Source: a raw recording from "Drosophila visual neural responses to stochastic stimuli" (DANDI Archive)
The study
The authors altered ion channel expression in single cell types of the fly's motion-detection circuit, to ask how the timing of excitatory and inhibitory inputs relates to the speed tuning of the direction-selective T4 and T5 cells. Neurons in the optic lobe of living flies were imaged by two-photon microscopy during visual stimulation.

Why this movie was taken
It is one of many recordings made to measure responses of individual cell types with and without manipulation. This female fly overexpresses the potassium channel slowpoke in Tm3, an excitatory medulla input to T4. Tm3 neurons carry GCaMP6f (brighter when calcium rises; 930 nm excitation). One grey panel shows fluorescence. The clip runs from 0 to 59.69 s in 195 frames, about 0.31 s apart, each the average of 4 raw frames, so faster changes are blurred. It is an excerpt (raw frames 5431-6210 of 11577). Times assume 13 Hz; the file's series header says 3 Hz, taken to be an error. Frames appear already motion-corrected, which can leave black margins and jumps; bleaching is not corrected. Contrast is fixed within the clip, with 1 px smoothing. Scale, orientation and the stimulus shown are unrecorded. Horizontal stripes or uniform background flicker are probably stray stimulus light. The clip was not chosen for its content and may be uneventful.

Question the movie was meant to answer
Does fluorescence in these Tm3 neurons change over the minute, and if so where, when and how quickly?

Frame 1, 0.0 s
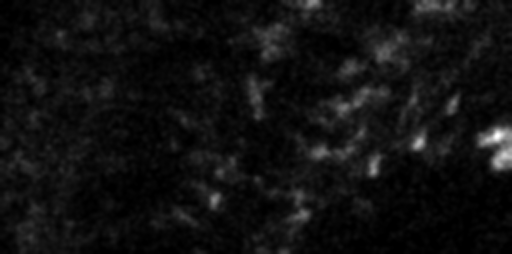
Tm3 neurons are repeating columnar cells of the fly's optic lobe, each sending a thin neurite through the medulla layers, with a further axon branch to the lobula. From other work, L1 drives them with inverted sign, so they depolarize when light increases, and their cholinergic terminals in medulla layer M10 excite T4 dendrites as one of the faster inputs. T4 compares that excitation with input from neighbouring columns, so Tm3 timing should matter for speed tuning. Here Tm3 carries extra slowpoke, a potassium channel opened by calcium and depolarization, which would probably hasten repolarization and shorten or shrink calcium responses. GCaMP6f reports calcium, not voltage, so it follows that effect indirectly and more slowly.

At this moment most of the labelled arbor is dim: short, slanted pieces of neurite and small swellings, probably varicosities or terminals cut by the optical plane, lie in a faint, patchy neuropil. Two adjoining profiles at the edge of the field are far brighter, and a few slender ones are intermediate. One frame cannot separate high calcium from dense indicator or better focus, so this is only a starting level. Transient rises at these swellings would indicate activity; a shared flicker would suggest stray stimulus light.

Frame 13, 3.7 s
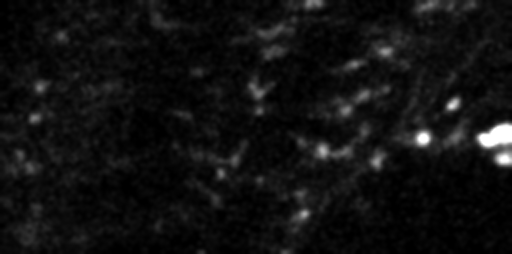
A small group of Tm3 profiles near the edge of the arbor brightens together at the end of this interval, and calcium entering during a shared depolarization fits the onset best. Until 2.8 s these profiles only waver, dimming and blurring with the rest of the arbor near 1.2 s and then partly recovering. The edge pair begins to rise by 3.1 s, and by 3.4 s both members have about doubled and the swelling beside them has more than doubled, while neurites toward the far side stay as soft as before. A slender profile nearby follows by 3.7 s. Blur therefore does not explain the start of the rise, and the unchanged cell-poor region below argues against stray stimulus light.

In the last step, at 3.7 s, fine neurites across the field do sharpen, elongated swellings become compact, and faint puncta appear on the far side. The tissue has therefore probably moved less during averaging, or shifted slightly in depth, adding to the final gain. A rise over two or three frames is well within GCaMP6f's reach. With no decay yet, slowpoke's effect cannot be judged.

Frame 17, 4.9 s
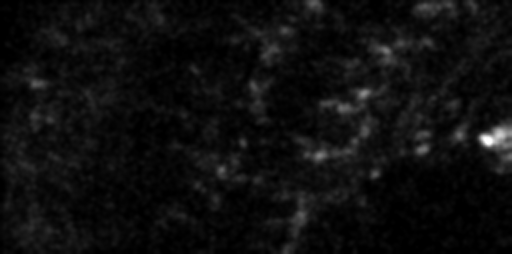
The bright Tm3 group falls back within about a second, as calcium clearance after a shared depolarization could make it do. The edge pair's upper member holds near its peak to 4.3 s and has lost roughly 40% by 4.9 s, while its lower neighbour drops to about a quarter. The pair sits partly at the display limit until 4.6 s, so its true fall may be steeper. Neurites in the middle of the arbor lose much less, and the arbor is then about as soft as when the pair began to rise, so blur alone is a weak explanation. Extrusion and buffering, with GCaMP6f's own kinetics, could act this quickly.

The swelling beside the pair shows that movement still contributes. It goes from one compact spot to two dimmer ones at 4.0 s, rebounds as a single bright, elongated body at 4.3 s, then fades and is double again by 4.9 s. Most profiles nearby stay single in those frames, so it is probably two close varicosities that enter the plane in changing proportions. The lower member's near-disappearance may also include a depth change. A faster fall due to slowpoke cannot be inferred without a control.

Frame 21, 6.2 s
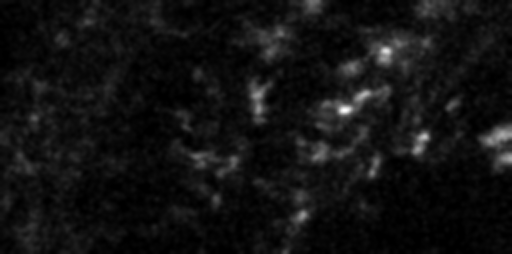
Activity appears to pass from the edge pair to the middle of the Tm3 arbor, although small changes in depth accompany it. From 4.9 to 5.8 s the upper member of the edge pair dims further while its lower neighbour becomes distinct, and one slender profile fades as another sharpens nearby. Calcium alone would not exchange neighbouring profiles like this, so the plane has probably settled on slightly different parts of the cells. A far-side punctum also brightens for about one frame at 5.2 s.

The last step differs. Between 5.8 and 6.2 s the swelling adjoining the central slanted neurite, the forked neurite, the slanted neurite itself and a swelling above it brighten together in place, the two swellings about twofold, while the edge pair does not and the far side stays dim. Stray light would not be so selective. Their outlines sharpen, but the signal summed over their surroundings doubles as well, which steadier tissue would not produce. Calcium entry into these branches therefore fits better, with a depth change as the main rival. Only one frame shows the rise, so its decay, and any slowpoke effect, remains unknown.

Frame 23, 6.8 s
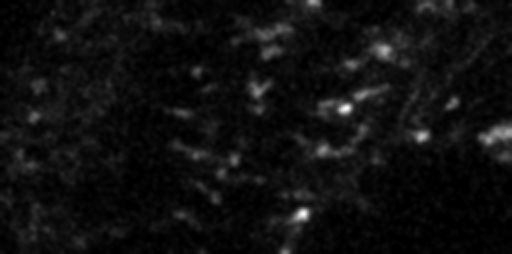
Several Tm3 profiles in the middle of the arbor share a brief rise here, one of the more convincing signs of a common calcium increase so far. The swelling adjoining the slanted neurite and the swelling above it climb further to 6.5 s, when the forked neurite also holds its gain, and all three are lower by 6.8 s, the forked neurite and the upper swelling most. A swelling lower in the arbor, on a short neurite, lags by one frame and is brightest at 6.8 s. Tm3 cells receiving common input, or input that arrives slightly later at one of them, could behave this way. The far side and the edge pair do not take part.

A depth shift or steadier tissue probably adds something, because fine processes emerge near the edge and in the middle of the arbor at 6.8 s as a slender profile becomes narrower. The swelling beside the edge pair is two sharp spots at 6.5 s, while other swellings are single and compact, then only one remains, so two neighbouring varicosities are more likely than one smeared by motion. The fading has only begun and cannot reveal slowpoke's effect.

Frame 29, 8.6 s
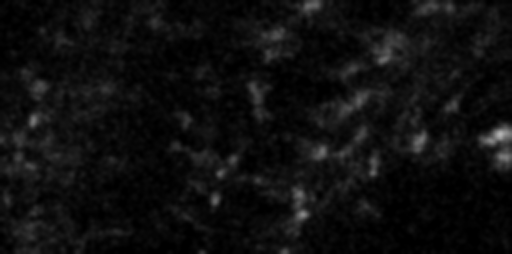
The Tm3 swellings that were bright at 6.8 s lose signal over about a second, completing a rise and fall that fits a brief calcium increase. The one adjoining the slanted neurite and the one lower on a short neurite fade stepwise to 7.7 s. When outlines sharpen again at 8.0-8.3 s, neither returns to its earlier level, so blur alone is a weaker explanation. Calcium extrusion and buffering after a brief depolarization could act this fast, though a different depth could also leave them dim.

A small punctum in the lower arbor, on the far side of the forked neurite, roughly doubles between 7.1 and 8.3 s and is much dimmer by 8.6 s, either through its own calcium or because the plane sharpened on it. Motion clearly affects the shared changes: neurites across the arbor blur together towards 7.7 s, sharpen, then blur again at 8.6 s. In the sharp frame at 8.3 s the upper member of the edge pair and the slender profile peak as the lower member dims, so their rise is not secure evidence of activity. The swelling beside the pair again alternates between double, single and elongated.

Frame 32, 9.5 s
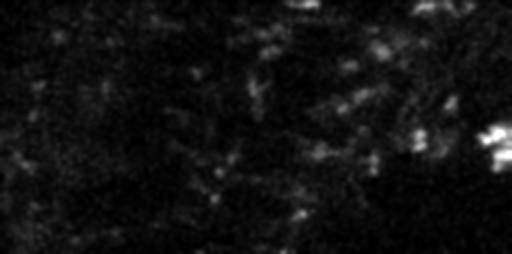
The Tm3 profiles at the edge of the arbor brighten again, and this time a calcium rise is more plausible than at 3.7 s. The edge pair changes little by 8.9 s, then brightens strongly at 9.2 s together with the neighbouring swelling, while the middle and upper arbor are still blurred. Steadier tissue would have sharpened those neurites too, and stray light would have lifted the dark region below. Depolarization of one or a few Tm3 cells could produce this local rise, but a depth shift remains possible because the lower member of the pair gains most and a faint profile emerges beside the swelling.

At 9.5 s the pair stays bright, whereas the swelling goes from one dominant spot to two more equal, dimmer ones. Other swellings are compact then, so two close varicosities again seem possible, though motion during scanning could also divide one. Top-edge profiles brighten only as the arbor sharpens, so theirs is weaker evidence. No decay is visible yet from which to judge slowpoke.

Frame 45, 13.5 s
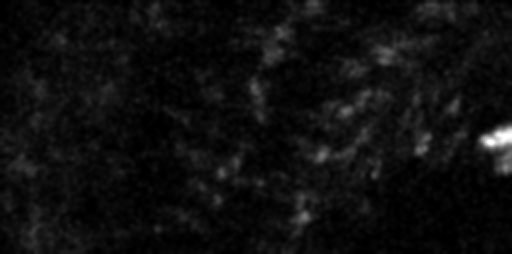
The part of the Tm3 arbor nearest the edge pair gives its broadest joint brightening so far around 11.7 s, and a calcium rise shared by several cells explains it better than refocusing. The earlier rise at 9.2 s first winds down: the neighbouring swelling falls back by 11.1 s, the pair's upper member by 10.2 s, and its lower member unevenly by 11.1 s. Then, within one frame from 11.4 to 11.7 s, both members of the pair, the slender profile, the slanted neurite, the profile bordering the dark region and the swelling above the slanted neurite rise by about 1.7 to 2.4 times. The swelling above peaks at 12.0 s, and by 12.3-12.6 s most have fallen.

The far half of the arbor neither brightens nor becomes clearly sharper at the peak, which disfavours stray light and field-wide steadying, though a local depth change could still contribute. Brief common depolarization, followed by buffering and extrusion of calcium, could give such a rapid rise and a fall of under a second. By 13.5 s the pair's upper member is intense as its lower one fades and the arbor dims: separate cells responding, or a plane shift. Slowpoke's effect stays unreadable.

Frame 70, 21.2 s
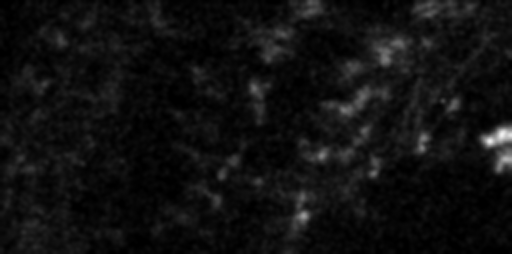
The brightest Tm3 profiles pass through a dip of several seconds and then recover together in a shorter, local event. The upper member of the edge pair stays intense to 14.8 s and is much dimmer by 16.0 s; its lower neighbour fades too. That slow loss fits a gradual shift in imaged depth at least as well as falling calcium. At 17.2 s, while the pair is subdued, puncta in the lower arbor and on the far side stand out sharply. Several stay up to 18.5 s, and a swelling on the lower short neurite peaks at 18.2 s, so refocusing in one sharp frame is not the whole explanation.

Between 18.2 and 19.7 s both members of the pair, the neighbouring swelling, the slender profile and the profile bordering the dark region then climb together. The swelling and the border profile are back down by about 20.3 s, the lower member with them. The far half of the arbor gains neither brightness nor sharpness meanwhile. Common input to neighbouring Tm3 cells could cause this rise and fall, with a local change of depth as the main alternative, since thin straight neurites emerge above the swelling by 21.2 s. Slowpoke's effect remains unreadable.

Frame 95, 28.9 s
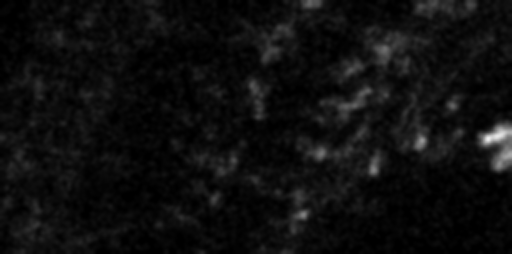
The upper member of the edge pair gives a candidate calcium transient in this Tm3 arbor, while other profiles come and go around it. It nearly doubles between 22.8 and 23.1 s, peaks at 23.7 s at more than twice its starting level and is back down by 24.6 s, with a brief rebound at 24.9 s. Its outline stays largely in place and the arbor as a whole is little sharper, so blur is a weak explanation. The neighbouring swelling and slender profile give no matching flash. A faint spot between swelling and pair does rise with it, and the lower member follows to a smaller peak at 24.0 s. Calcium entry into one Tm3 cell, then extrusion and buffering, could do this, though depth may contribute.

Elsewhere the far-side puncta come up at 23.4-24.0 s and again at 26.5 s, then fade by 27.7 s, when the lower member and neighbouring swelling brighten in one frame and sink again by 28.0 s, returning at 28.6-28.9 s. Such exchanges point to movement in depth. A lower-arbor punctum doubles at 27.7 s and fades over about a second, a course that also fits local calcium. Slowpoke's influence on these decays cannot be judged.

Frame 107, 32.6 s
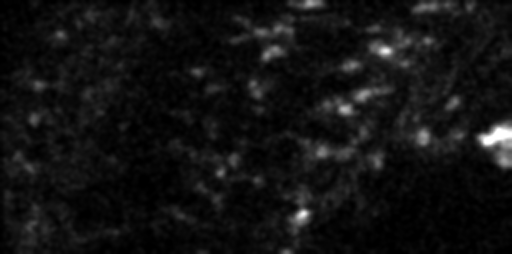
The Tm3 arbor switches between two sets of visible parts within about 0.6 s, so brief tissue movement in depth probably contributes strongly. The lower member of the edge pair, the slender profile and the swelling near the pair are dim together at 29.5 s and bright together at 32.0 s. By 32.6 s the first two fall as the pair's upper member, the slanted neurite, swellings in the upper and lower arbor and far-side puncta brighten and become compact. Similarly, at 29.8 s a neurite on the far side appears for a single frame as the lower member drops.

A shared depolarization could raise calcium in several columns that fast, but it would not by itself sharpen outlines or dim the other set. Some calcium rise may be hidden in this last step. The upper member, and the swellings in the upper and lower arbor, gain more signal than the far-side puncta do, so the gain is uneven and not simply one of focus. With no decay yet for any of them, slowpoke's effect remains unreadable.

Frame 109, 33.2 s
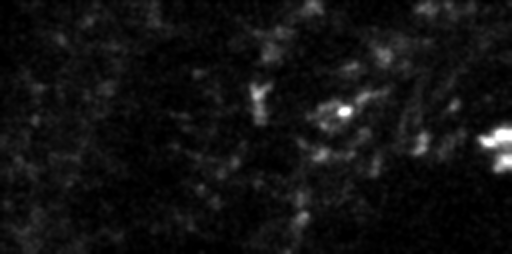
The Tm3 swelling adjoining the slanted neurite produces one of the better local calcium candidates so far, while tissue movement still explains much of the rest. It changes little to 32.9 s, then brightens sharply by 33.2 s, compact and in place, although the attached neurite does not brighten and swellings in the upper arbor fade and blur. Neither stray light nor general sharpening would be this selective. Calcium entry confined to one varicosity, or arriving there most strongly during depolarization, could do it within one frame interval.

The forked neurite brightens in the same step, as it did near 6.2 s, so the two may share input. However, its stem also lengthens into view and fine processes appear around the swelling, so a new depth could reveal both. The lower member of the edge pair returns as far-side puncta fade, again the familiar plane exchange. With no decay yet, slowpoke's effect cannot be judged.

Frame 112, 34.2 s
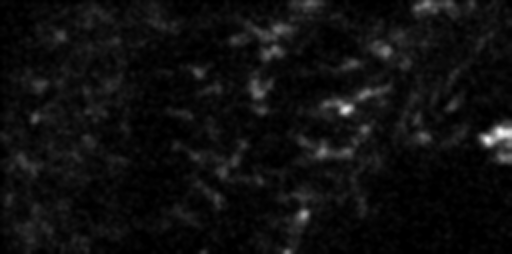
The Tm3 swelling adjoining the slanted neurite now shows the fall its calcium candidate lacked: it is slightly dimmer at 33.5 s and much dimmer by 33.8 s. At 34.2 s the attached neurite sharpens, yet the swelling recovers only partly, so blur alone does not explain the loss. Extrusion and buffering after a brief calcium entry could act this fast, with GCaMP6f's own kinetics setting part of the decay.

Depth change still competes. The fine processes around the swelling and the stem of the forked neurite fade as well, while neurites in the upper and lower arbor and far-side puncta emerge, the familiar exchange of profiles. The edge pair's upper member, however, holds to 33.5 s and then dims as the far-side set returns, the reverse of 32.6 s. A simple two-plane switch would not do that, so falling calcium in that cell is possible. Without a control, neither decay can be credited to slowpoke.

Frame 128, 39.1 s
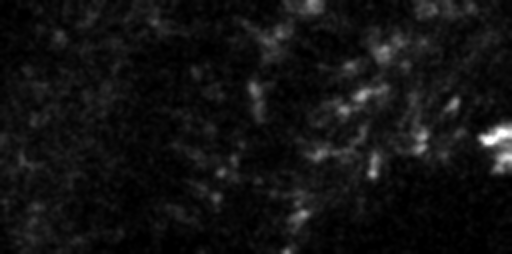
The Tm3 arbor shows local rises in three different places here, one after another. At 35.1 s two far-side puncta about double and stay high at 35.4 s, with the pair's lower member also up in the first frame, so a two-set plane exchange is too simple. The arbor then blurs and dims by 36.6 s. At 37.2 s a punctum and short neurites in the lower arbor, beyond the forked neurite, flare: the punctum more than triples in one frame and is still about twice its starting level at 38.2 s. The whole arbor sharpens in the first of those frames, which probably exaggerates the peak and explains a neurite seen best then. Yet the punctum outlasts the sharpness by nearly a second, so calcium entry followed by clearance fits it well.

From 38.2 to 39.1 s the part nearest the edge pair brightens jointly: the pair, the slender profile, the neighbouring swelling, the slanted neurite and a profile at the border of the dark region. The far side stays dim, so stray light is unlikely. Depolarization in neighbouring cells could do this, though the border profile was only a faint spot before, so a new depth may contribute. Slowpoke's effect remains unreadable.

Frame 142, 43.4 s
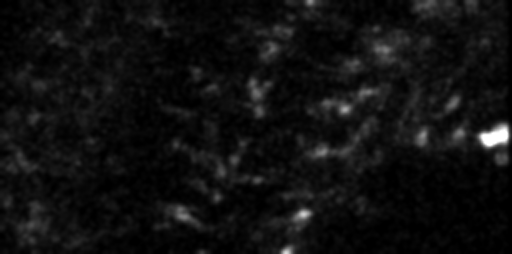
The Tm3 cells near the edge pair partly decay after 39.1 s, then brighten again, which leaves a shared calcium rise possible but mixed with movement. By 40.3 s the slanted neurite, the neighbouring swelling, the slender profile and the profile bordering the dark region have all fallen, the border profile to less than half, as extrusion of calcium could produce in about a second. The pair's upper member barely changes, however, and at 40.6 s the swelling and the border profile are back in one frame, which is more like the tissue returning to a depth.

The lower member is brightest at 41.5-42.2 s, the slender profile at 41.8 s and the upper member at 41.8 s. Between 42.2 and 43.1 s the lower one then collapses to a faint remnant, and by 43.4 s the border profile has gone, while a spot emerges between the swelling and the pair and a far-side neurite appears for one frame. The plane has probably moved, and the image also shifts enough to cut off the outer edge of the pair.

The upper member dims at 42.5-43.1 s and is bright again at 43.4 s as the arbor sharpens. Steadier tissue accounts for that rise at least as well as calcium, and it says nothing about slowpoke.

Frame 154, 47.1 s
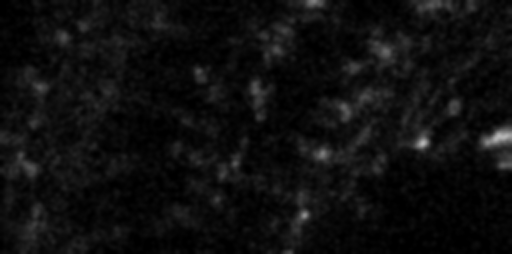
The brightest Tm3 profile, the upper member of the edge pair, loses about half its signal by the end of this interval, and falling calcium may be part of the cause. It dips at 44.6 s as the arbor blurs, recovers by 45.2 s, then declines to its lowest level at 46.8-47.1 s. The neighbouring swelling is compact and bright in that last frame, so blur shared across the arbor does not account for the loss. A changed plane still competes, since the lower neighbour becomes clearer at 45.2-45.5 s and the spot between swelling and pair has faded by 44.0 s. The swelling briefly splits into two dim spots at 44.6 s while most profiles around it stay single.

Far-side puncta brighten in turn as the pair declines. At 46.2 s two of them step up, one about twofold, along with the forked neurite. The arbor is sharper in that frame, but both puncta keep their level at 46.5 s when the near arbor has softened, and they fade towards 47.1 s. A local calcium rise, cleared within a second, fits this course, although far-side sharpness also remains fairly high at 46.5 s, so refocusing is not excluded. Slowpoke's effect remains unreadable.

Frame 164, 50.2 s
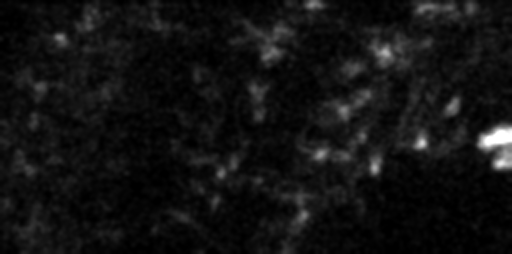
The Tm3 profiles nearest the edge pair brighten together by 50.2 s, repeating the grouping seen at 39.1 s, so a shared calcium rise is again possible. The pair recovers in two phases: its upper member gains signal and its lower one reappears by 48.3-48.6 s, then in a single frame, from 49.8 to 50.2 s, the upper member gains by more than half and the lower one doubles, along with clear gains in the slender profile, the neighbouring swelling and the profile bordering the dark region. The far side gains much less and the arbor is little sharper, which disfavours stray light and steadying alone. Common input depolarizing neighbouring Tm3 cells could do this.

A depth change probably prepares the rise, because the lower member and border profile emerge before the main step. The swelling also alternates: compact at 48.6 s, divided and dim at 49.2 s, compact and bright again at 50.2 s, which suggests small, reversible movements. At 48.0 s the forked neurite brightens as its stem comes into view, as at 33.2 s. A far-side punctum is also raised from 47.7 to 48.6 s, so that moment may be local activity or refocusing. With no decay yet, slowpoke's effect remains unreadable.

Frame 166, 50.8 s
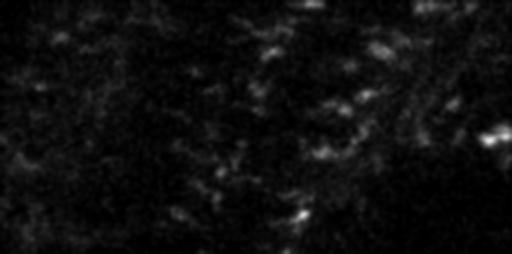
The Tm3 profiles near the edge pair lose their joint brightness in two successive steps over about 0.6 s, through some mixture of calcium clearance and a depth shift. At 50.5 s the upper member is somewhat dimmer but still intense, while the lower one has already halved and the neighbouring swelling, slender profile and border profile have begun to fall. By 50.8 s all five are lower again: the upper member resolves into two spots and the lower one almost vanishes.

The arbor softens in the first step, so blur may share in it. Blur is not the cause of the second, because the slanted neurite and a lower-arbor swelling become compact and brighter in the same frame. A parallel fall in five profiles after a parallel rise is what brief common depolarization would leave as calcium is extruded and buffered. A faint spot becomes distinct between the swelling and the pair, however, just as the lower member and border profile go. The same exchange happened by 43.4 s, so the tissue has probably returned to a similar depth, and the lower member's near-disappearance is better explained that way. Slowpoke's effect cannot be read from this decay.

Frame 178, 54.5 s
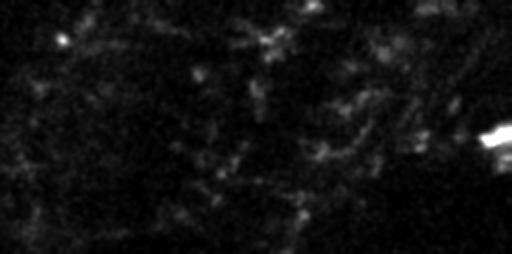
The upper member of the edge pair gives one of the stronger calcium candidates in this Tm3 arbor. It stays subdued to 52.9 s, rises by 53.2 s and has more than doubled by 53.5 s, while the arbor is still soft, then holds that level to 54.5 s. The neighbouring swelling and slender profile show no comparable rise, so blur and stray light are weak explanations. The faint spot between swelling and pair is visible at both 50.8 and 53.8 s, suggesting similar depths, yet the member is far brighter the second time. Sustained or repeated depolarization of one Tm3 cell could do this.

Depth still shifts: the lower member gains signal with the upper one at 53.2-53.5 s, drops out at 53.8 s and is back by 54.2 s, while the upper one stays steady throughout. At 54.5 s a single far-side punctum flashes to about three times its level in one frame, without its surroundings brightening alike, which fits local calcium entry better than refocusing. The swelling is double then, as the lower member appears to be. Two close varicosities are the likelier reading for the swelling, because most nearby profiles stay single when it divides. With no decay yet, slowpoke's effect remains unreadable.

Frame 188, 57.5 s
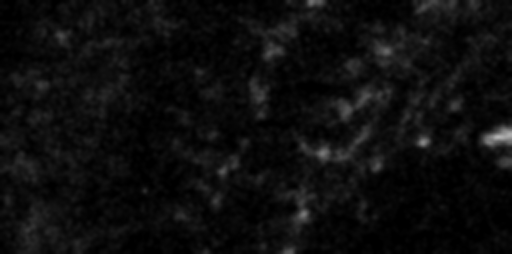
The upper member of the edge pair now shows the decline that its calcium candidate lacked. It holds its plateau to 54.8 s, loses about 30% in the next frame, and by 56.0 s is at half, falling a little further by 57.5 s, with its outline largely in place. Blur is a weak explanation, because it barely recovers in the sharp frame at 55.4 s or when mid-arbor neurites sharpen again at 56.6-56.9 s. After a depolarization ends, extrusion and buffering could lower calcium this way, with GCaMP6f's own kinetics adding to the decay. A depth change remains possible, since the lower member also fades.

The far-side punctum that flashed at 54.5 s declines over the same period, still raised at 54.8 s and back near its starting level by 56.0-56.3 s. The sharp frame at 55.4 s restores it only slightly, so a calcium transient with a decay of about a second is now the better reading. Lower-arbor puncta stand out only in that sharp frame, probably through steadier tissue.

The neighbouring swelling alternates between double and single, as two close varicosities would when small movements change which is in focus. Without a control or stimulus record, neither decay can be credited to slowpoke.

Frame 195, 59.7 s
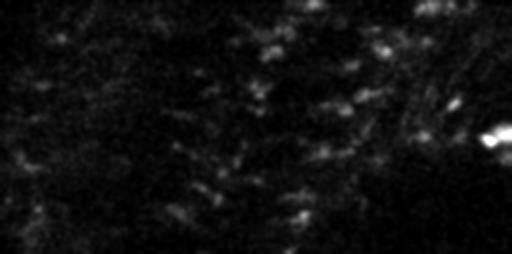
The upper member of the edge pair and the slender profile end the clip brighter, and calcium entry probably adds to a gain in sharpness. The arbor is sharp at both 58.2 and 59.7 s, yet both profiles are much brighter the second time. The upper member sinks to its lowest level at 58.8 s and then climbs from 59.1 s, starting while the arbor is still soft, whereas the slender profile gains most in the last step. Common input to neighbouring Tm3 cells could do this. Depth still shifts: the lower member brightens by 59.4 s and fades at 59.7 s, as the spot between swelling and pair becomes clearer. The swelling goes from compact to double and back to single, as before.

Over the minute, the largest Tm3 signals lie near this edge, but proportional changes are as large in a few mid-arbor, lower and far-side swellings, over fractions of a second to a few seconds. The joint rises near 3.4 and 11.7 s, the upper member's rise at 53.2 s and fall by 56.0 s, and the isolated flashes at 33.2, 37.2 and 54.5 s are the best calcium candidates. Movement confounds many others, and slowpoke's effect needs stimulus timing and control cells.

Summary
Tm3 neurons carry light-increment signals through the medulla and, from other work, excite T4 dendrites (PMC5435463). Here they overexpress slowpoke, a calcium- and voltage-gated potassium channel that probably speeds repolarization; GCaMP6f reports the resulting calcium only indirectly. Over the minute most of the arbor stayed dim, and no calcium wave or sustained rise spread through it. Instead, local groups of profiles rose and fell briefly. The pair at the field edge and the profiles beside it brightened together near 3.1-4.3 s, 9.2 s, 11.7 s, 19.4 s, 39.1 s and 50.2 s. Mid-arbor profiles shared a rise at 6.2-6.8 s. The pair's upper member also rose at 23.1-23.7 s and 53.2-54.8 s. Single swellings or puncta flashed at 33.2 s (adjoining the slanted neurite, with the forked neurite), 37.2 s (lower arbor) and 54.5 s (far side). Meanwhile profiles sharpened, blurred or replaced one another, so the tissue probably moved, including in depth, and many brightness changes cannot be assigned to calcium.

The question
Partly answered. Tm3 fluorescence clearly changes. The largest signals lie in and near the edge pair, but proportional changes of two- to threefold also occur in mid-arbor, lower and far-side swellings. Rises take one to three frames (about 0.3-1 s) and falls mostly 0.5-1.5 s, with slower drifts over several seconds; faster changes are averaged away. The best calcium candidates are the joint rises that began or peaked without the far arbor sharpening (3.1-3.4 s and 11.7 s), the upper member at 53.2-56.0 s, and the isolated flashes at 33.2, 37.2 and 54.5 s, each with a visible decay. The exchange of profiles at 32.6 s and the blur at 8.6 s show how movement mimics activity. The dark region stays dark, so stray light is not the main cause. Clips from two other slowpoke flies and one control fly varied on timescales from about 0.4 to 2 s without separating by genotype, and their stimuli are unrecorded. Neither visual responses nor slowpoke's effect can be judged.

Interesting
1. The edge pair's two members tend to rise together, yet sometimes part: at 53.8 s the lower one drops out for a frame while the upper stays bright. They could belong to different Tm3 cells with overlapping input; Tm3 processes do not map onto single columns (PMC5435463). Confidence is low to moderate, because depth shifts also separate them. Sparse labelling, a calcium-insensitive second fluorophore and receptive-field mapping would test this.

2. Single varicosities can flash almost alone: at 33.2 s a swelling doubles without its attached neurite, and at 54.5 s a far-side punctum triples. Calcium entry may be concentrated in varicosities, where slowpoke could act locally. Confidence is low to moderate: the arbor did not sharpen as a whole at 33.2 s, but depth was changing nearby. Fast volumetric imaging of single Tm3 cells, with slowpoke localized and calcium channels knocked down, would test it.

3. Profiles near the pair brighten together repeatedly, most clearly at 3.4, 11.7 and 50.2 s, while the far side gains little. Neighbouring Tm3 cells may share input, from L1 or through lateral circuits; each is known to pool more than one column (PMC6338461). Confidence is low to moderate, since border profiles sometimes enter the plane at the same times. Local light stimuli, L1 silencing and a stable reference channel would separate common drive from movement.

